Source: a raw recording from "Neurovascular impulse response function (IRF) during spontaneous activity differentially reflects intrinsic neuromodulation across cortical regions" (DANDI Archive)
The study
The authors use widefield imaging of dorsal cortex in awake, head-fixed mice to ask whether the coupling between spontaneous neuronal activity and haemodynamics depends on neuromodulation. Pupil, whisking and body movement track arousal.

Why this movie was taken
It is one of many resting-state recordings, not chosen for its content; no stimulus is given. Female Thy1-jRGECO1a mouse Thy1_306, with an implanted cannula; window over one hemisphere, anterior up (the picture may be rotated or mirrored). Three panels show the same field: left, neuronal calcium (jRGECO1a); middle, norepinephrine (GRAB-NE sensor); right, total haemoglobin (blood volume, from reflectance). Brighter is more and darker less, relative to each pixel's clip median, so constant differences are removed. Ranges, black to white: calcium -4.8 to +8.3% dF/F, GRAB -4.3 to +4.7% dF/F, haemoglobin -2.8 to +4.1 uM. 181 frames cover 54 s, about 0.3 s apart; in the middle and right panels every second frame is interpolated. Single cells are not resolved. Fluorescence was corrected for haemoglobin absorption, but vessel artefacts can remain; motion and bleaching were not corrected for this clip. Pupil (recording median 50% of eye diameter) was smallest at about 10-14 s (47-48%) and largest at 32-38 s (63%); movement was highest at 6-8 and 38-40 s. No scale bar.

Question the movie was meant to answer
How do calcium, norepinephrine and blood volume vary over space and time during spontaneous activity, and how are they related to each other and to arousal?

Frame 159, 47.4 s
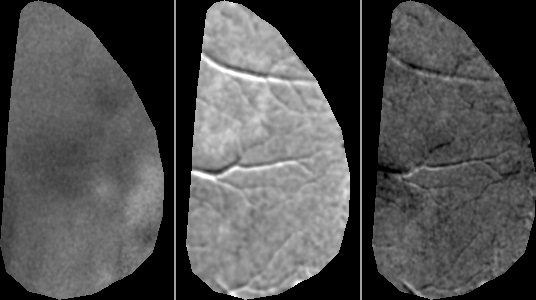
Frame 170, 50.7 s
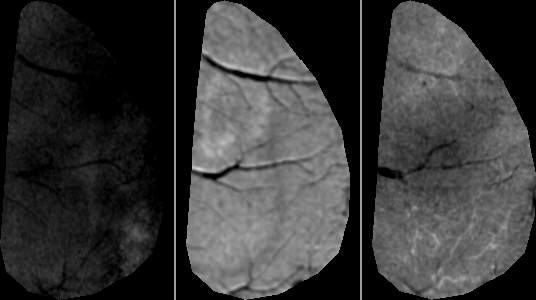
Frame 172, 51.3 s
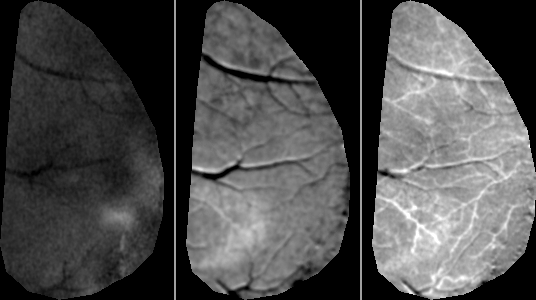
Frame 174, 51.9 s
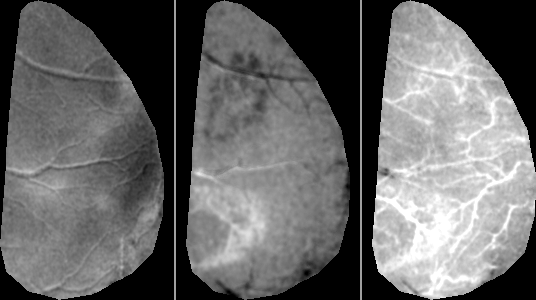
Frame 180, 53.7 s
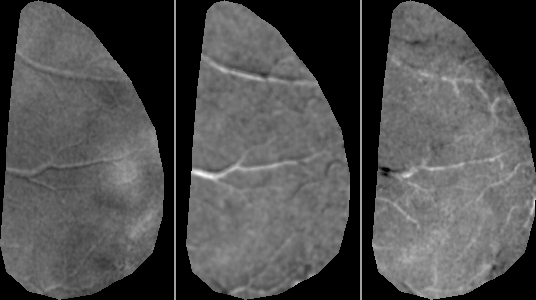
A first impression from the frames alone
Largest arterial dilation follows near-complete neuronal silence after a high-norepinephrine period. Frames show calcium very low almost everywhere at 50.7 s, fine posterior arteries already filling then, and all arteries and tissue full by 51.9 s while calcium is only returning to its median. Similar but smaller fillings followed troughs at 10.8 and 27.0 s. A delayed response to excitatory firing cannot easily explain it, as no matching burst preceded it. Norepinephrine had fallen from about 1.6% at 48.0 s. Inference: withdrawal of constriction, a brief drowsy episode, inhibitory-neuron vasodilators or rebound. In other mice, sleep transitions dilate arterioles strongly.

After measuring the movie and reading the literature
Cortical vessels fill as brain activity dips
In an awake resting mouse, the biggest widening of brain-surface vessels in a 54-second recording began while nerve-cell activity was at its lowest, and smaller fillings went with other dips in two recordings of this mouse but not clearly in three other mice; the cause is untested and may simply be pauses in whisking.

What failed or is missing comes first. No EEG, drug or vessel-diameter data exist for this animal, so the cause is untested. The trough-filling link is not established outside one mouse, and half of all fillings (18 of 36 in five movies) start without a deep calcium trough.

Blood vessels on the cortex normally widen about a second after neurons become more active. Here the order was reversed once, clearly. Around 49.5-51 s calcium sank across the hemisphere to its clip minimum (-3.7%), and arteries and tissue began to fill while it was low: haemoglobin rose from -1.25 uM at 50.4 s to +2.83 at 51.6 s, nearly twice the next filling, as calcium returned to its median. Whole vessels brightened, so this is not movement.

Could the processing have made it? Every second haemoglobin frame is interpolated, which created the 'posterior arteries first' impression, but the trough effect survives without forward interpolation and with haemoglobin darkening added to or removed from calcium. Median subtraction makes 'silence' unprovable. Each clip is 54 s of ten minutes, so frequency is unknown.

In this mouse's two clips, eight troughs besides the main event were followed by a 0.92 uM rise (p<0.0005). Seventeen troughs in three other animals gave 0.29 uM (p=0.10), a weak negative because the same test also misses ordinary coupling in 847. The largest fillings in 839 and 847 came with high calcium. Filling starts before calcium recovers in 8 of 9 troughs here, but shifted data do so nearly as often, so that order is descriptive only.

Behaviour may explain much of it. Whisking and movement were at their minimum at 48-50 s and then resumed. Haemoglobin rose after low whisking in four of five movies, and once whisking is included calcium adds nothing in this mouse. Norepinephrine signal fell at 9 of 9 troughs, fitting the source's vasoconstriction theme and a proposal for sleep. But GRAB recovered at 50.4 s and dropped again only with the filling, mirrors haemoglobin at zero lag, and the mutant sensor couples locally in both directions. Seven GRAB falls without a deep trough brought little filling; 847 even shows a positive GRAB-blood relation.

I favour an arousal pause with relaxed tone (40%) over resumed whisking (30%); the two cannot be separated in 2 s bins. Sleep dilation is the nearest known result. What remains new is a short, awake case in one mouse. Trough-aligned averages over full recordings, with frame-rate behaviour and the adrenergic-block sessions, would settle it.

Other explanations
(a) Resumed whisking or movement drives a fast dilation that overlaps the trough, about 30%: change in whisking vs HbT change r = 0.60, 0.42, 0.06, 0.15, 0.61, beyond shift in 2 movies and borderline (p=0.05) in this one; whisking-evoked HbT rises are known (PMC7758068). Not separable from the best explanation in 2 s bins. (b) Drowsy or microsleep episode, about 10%: pupil was above the recording median; the 10.8 s event with small pupil fits better. (c) Vasodilator interneurons or rebound, about 10%: not measured; only Thy1 excitatory calcium is imaged. (d) Systemic cause (breath, pressure, CO2), about 5%: fits the uniform field; unmeasured. (e) Artefact, about 5%. Haemoglobin darkening of calcium: adding 0.3-1.0% per uM back, or removing 0.6, leaves the same-mouse trough effect (0.76-1.00 uM, all p<0.0005) and the main minimum at 50.7-51.0 s. Motion: ordinary scores. GRAB is suspect: patch-minus-neighbour GRAB mirrors HbT at zero lag (r=-0.77; -0.87 in 839), a posterior area brightens with HbT, the mutant sensor shows local r from -0.6 to +0.7, and 3-9% red-to-green crosstalk is reported for such a system (PMC11177117).

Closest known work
Nearest: PMC7758068 (opened, passages): NREM and REM bring HbT and arteriole dilation 2-5 times larger than sensory-evoked, and whisking raises HbT. Same: large dilation tied to low arousal. Differs: long sleep bouts scored with LFP/EMG; here seconds, pupil above median, a few uM. Left as new: a second-scale, awake calcium-trough filling, in one mouse. PMC12604857 (opened, passages): discussion proposes that NE decreases in NREM release vessels from tonic constriction; same mechanism, for sleep. PMC10592480 (opened, passages): simultaneous jRGECO1a and haemodynamics in awake mice; haemodynamic correlation states follow neuronal ones; no trough-aligned filling in the passages read. PMC13447528 (opened, passages): spontaneous CBF correlates positively with gamma and negatively with low-frequency EEG power; no calcium-trough events in passages read. PMC10089924 (opened, passages): astrocytes signal when arousal-driven neuronal activity is reduced; haemodynamics contaminates GRAB-NE; no vascular result in passages read. PMC11177117 (opened, passages): method; haemoglobin correction described for the green channel, 3-9% crosstalk.

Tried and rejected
Posterior-first spread (not resolvable). Lagged calcium, GRAB and joint models (no useful skill). GRAB fall alone as trigger. 'Onset before calcium recovery' as a statistic: 8/9 but equal to shifted data; kept only as description of the one event. Local match of trough depth and filling: spatial r -0.35, not tested against autocorrelation. Positive control: the same aligned test on calcium PEAKS gave no significant result in any movie, including 847 (0.13 uM, p=0.43), where cross-correlation does find calcium leading HbT (0.77 at 0.9 s); the aligned test is therefore insensitive to ordinary coupling, and its negatives in other animals are weak. Other animals reach p=0.03-0.05 (0.40-0.45 uM) only if 0.6-1.0% per uM is added back to calcium, and p=0.36 if 0.6 is removed. Mutant movie as trough control: no calcium. Tenth literature search refused.

